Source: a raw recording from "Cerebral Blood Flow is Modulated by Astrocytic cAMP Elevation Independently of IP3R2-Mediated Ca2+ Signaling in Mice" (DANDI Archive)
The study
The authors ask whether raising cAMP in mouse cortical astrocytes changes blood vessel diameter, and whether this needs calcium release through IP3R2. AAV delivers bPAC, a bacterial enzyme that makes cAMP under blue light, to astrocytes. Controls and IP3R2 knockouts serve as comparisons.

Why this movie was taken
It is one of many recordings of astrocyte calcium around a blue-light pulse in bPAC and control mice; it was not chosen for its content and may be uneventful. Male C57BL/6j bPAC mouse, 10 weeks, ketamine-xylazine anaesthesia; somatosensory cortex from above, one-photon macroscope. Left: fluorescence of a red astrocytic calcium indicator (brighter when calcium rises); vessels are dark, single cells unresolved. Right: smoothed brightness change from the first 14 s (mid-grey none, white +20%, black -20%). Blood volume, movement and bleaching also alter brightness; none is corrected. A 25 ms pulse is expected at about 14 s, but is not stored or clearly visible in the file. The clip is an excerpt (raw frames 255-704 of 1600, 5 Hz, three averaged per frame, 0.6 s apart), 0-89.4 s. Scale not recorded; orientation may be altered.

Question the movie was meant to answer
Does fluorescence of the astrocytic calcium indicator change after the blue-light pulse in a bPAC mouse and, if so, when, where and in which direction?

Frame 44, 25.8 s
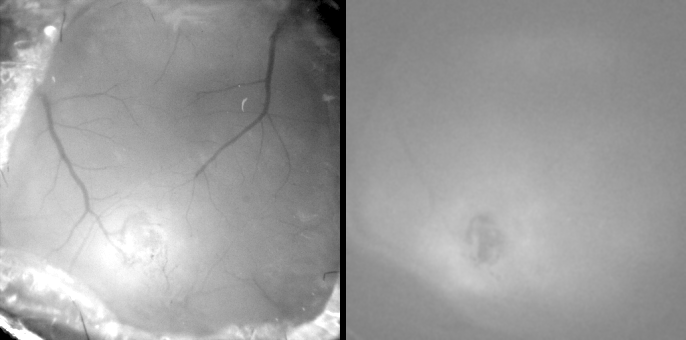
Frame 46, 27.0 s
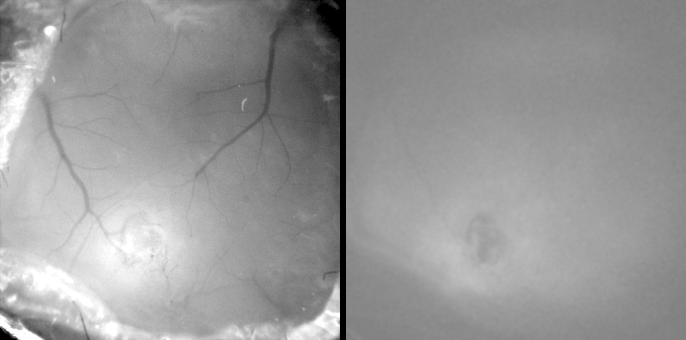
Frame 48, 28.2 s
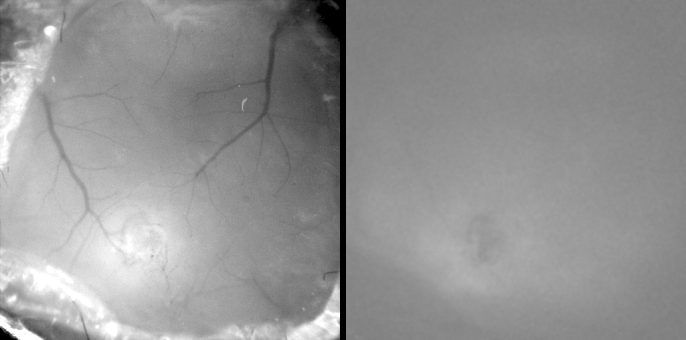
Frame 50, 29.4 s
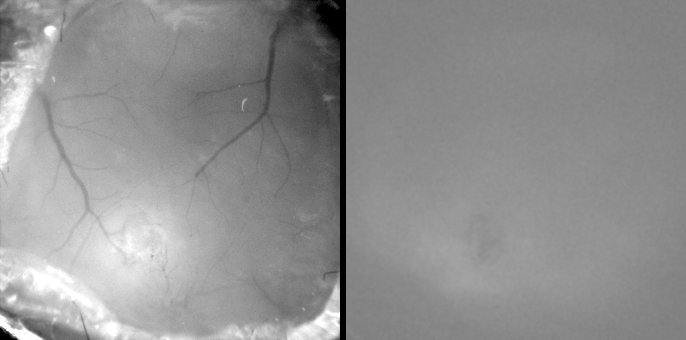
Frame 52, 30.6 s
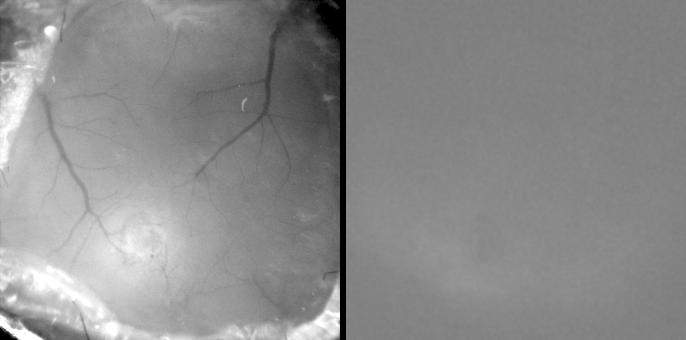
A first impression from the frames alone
The straight fall into an undershoot may be two overlapping signals. The signal falls almost linearly at about 2% per second from 25.8 to 30.6 s, with no slow tail, and then sinks to about 2.4% below baseline by 39 s. Simple clearance of a shrinking calcium load should slow as it empties. A slower negative process, such as extra blood absorbing light, could begin during the fall, straighten it and then appear alone as the dip. If so, calcium would recover later than the fluorescence suggests and the transient duration would be underestimated. This bears on the study's link between calcium and vessels, because the start of a vascular effect could be hidden inside the calcium decay. Pooling of staggered cells, or drive that is still switching off, remains an alternative.

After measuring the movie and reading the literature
Signal settles below baseline after cAMP-evoked calcium rise
After a light pulse that makes cAMP in astrocytes, the calcium-indicator signal rises, falls and settles below its starting level in all four bPAC recordings examined (three mice), but its cause was not measured, and the nearly straight fall does not by itself show two overlapping signals.

The decisive tests - reflectance, a calcium-insensitive fluorophore, single-cell traces - are not in these files, so what lowers the signal is untested.

In this bPAC mouse the red astrocyte calcium indicator brightens after the light pulse, peaks at 23.4 s and fades. Between 25.8 and 30.6 s it falls at 1.6% per second, straight within noise. Two parts of the description needed changing. There is a tail, seen as the slope weakens from about 29 to 40 s. And the 'dip' is a lasting shift, -2.75% at 45 s and still below baseline at 89 s, of which about 1% can be drift.

All four bPAC recordings, from three mice, end below baseline, and still do after either drift correction (-1.8 to -7.4%). Neither of two controls has a rise and plateau. One control, however, declines faster after the pulse and reaches -1.4% corrected, near this movie's -1.8%. The three larger recordings carry the claim. In two of them (014, 018) the late trace creeps up by about 1% per minute, so permanence is not claimed; the excerpt ends at 89.4 s.

A negative offset is needed to describe the decay in 4 of 4. Its start cannot be dated: steps at 23 and 29 s fit equally well. Nor does it guarantee a straight fall: straight in 2 of 4, slightly curved in one, strongly curved in one. A rounded peak passing into an exponential tail has a straight middle anyway (inference). If the offset is not calcium, adding it back lengthens the half-width from 8.6 to 9.1-9.6 s and delays the return to 10% from 31.5 to about 35.5 s; part of that correction is drift.

The plateau shares the map of the rise in 4 of 4 (r -0.95 to -0.98; partial -0.81 to -0.99), which leans towards the activated astrocytes' own emission. Against this, plateau and peak are not strictly proportional across blocks or recordings, and absorption in the same patch would look similar. Large surface vessels do not widen by more than 1% in this movie after 30 s, but one of three gains slightly in depth, and capillaries are unresolved. Blood stays at about 0.3.

Could processing make it? Averaging three frames and spatial smoothing blur by under a second and cannot create a lasting offset. Normalising to the first 14 s without bleaching correction does enlarge it. Display clipping affects peaks in 026, 014 and 018, not plateaus, and not this movie.

Absorption cross-talk is well known (PMC5003860; PMC12119086). The source paper was not available; only its record was read.

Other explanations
1. Blood absorption (reader's mechanism), 0.3. For: the 560 nm excitation in the record is absorbed by haemoglobin; absorption cross-talk is established (PMC5003860; PMC12119086); cAMP effects on vessels are the study's subject; plateau does not scale strictly with the rise (same mouse: peak x3.1, plateau x2.2); plateau/peak varies across blocks, -0.24 to -0.48 in main, and in 018 the plateau map is visibly shifted from the peak map. Against: of 3 vessels traced in main, none widens by more than 1.0% after 30 s (one is +0.3 to +1.0%, two are mostly negative), where a simulated 5% dilation reads +3.3 to +8.5%. Vessel depth falls on the plateau in 2 of 3 main vessels but rises by 0.5-1.0% in the third; in 026 and 014 one of three likewise rises slightly. Only large surface vessels were resolved; parenchymal blood volume is untested. The small vessel-contrast rise (+0.085%) also occurs with bleaching in both controls, so it is weak evidence.
2. Calcium really below rest, and 3. indicator dimming (pH, photoswitching), together 0.5; not separable here. mApple-type red indicators photoswitch in blue light (PMC6422079); the indicator's type is not recorded. Control steps at 14 s are -0.5 to +0.1%.
4. Drift/bleaching. Larger than I first stated: it can supply about 0.8-1.0 of the 2.8% in main, and up to 2.4 of 7.2% in 014. Control 141, corrected by its own pre-pulse slope, is -1.4% at 45-60 s, close to main's -1.8%; it gets there by steady decline, not by a plateau. Main alone is therefore modest evidence; the three larger bPAC recordings (-3.7 to -7.4% corrected) carry the claim.
5. Staggered responses, about 0.3 as a contributor to shape: block half-fall times span 27.8-29.2 s (5-95%); staggering within blocks is untested.
6. Motion: excluded laterally; focus change untested.

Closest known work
Nearest opened: PMC5003860 (passages), review of wide-field mapping: haemoglobin absorption multiplies fluorescence and should be measured by reflectance. Same: the confound and the remedy. Differs: no bPAC and no astrocyte cAMP in the passages read. Left as new: only the described sub-baseline plateau after bPAC-evoked astrocyte signals, cause unknown.
PMC12119086 (opened): GFP signals change with haemodynamic occlusion in wide-field and two-photon imaging of mouse cortex, so the reader's two-photon check is not free of it. Differs: behaviour and visual events.
PMC10487464 (passages): related group, optical Gq activation in astrocytes and vessels; not cAMP; no sub-baseline calcium in passages seen.
PMC6981284 (passages): astrocyte calcium and cAMP in vivo; no sub-baseline calcium or bPAC found in the terms searched.
PMC6422079 (passages): red-indicator kinetics (reported in-cell decays are sub-second for fast variants) and photoswitching.

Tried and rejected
Fixed 25.8-30.6 s window as a cross-movie test of straightness: unfair because peaks differ in time, replaced by a matched fraction of the fall; 014 then counts as straight. Pulse-plus-step fits: starting-value dependent, not used to date the offset. Exponential to a free level from 24 s: poor in main, rms 0.55. Vessel-width changes around the peak (-4.4 to +5.4%): follow tissue brightness gradients, not read as diameter. Vessel contrast in 026 near the peak: affected by display limits. PCA in linear units: first component 98-99%, second early then drifting; no clean vascular course, and multiplicative absorption would need logarithms. Vessel output for control 141 was cut off. First multi-movie script failed and was rerun.

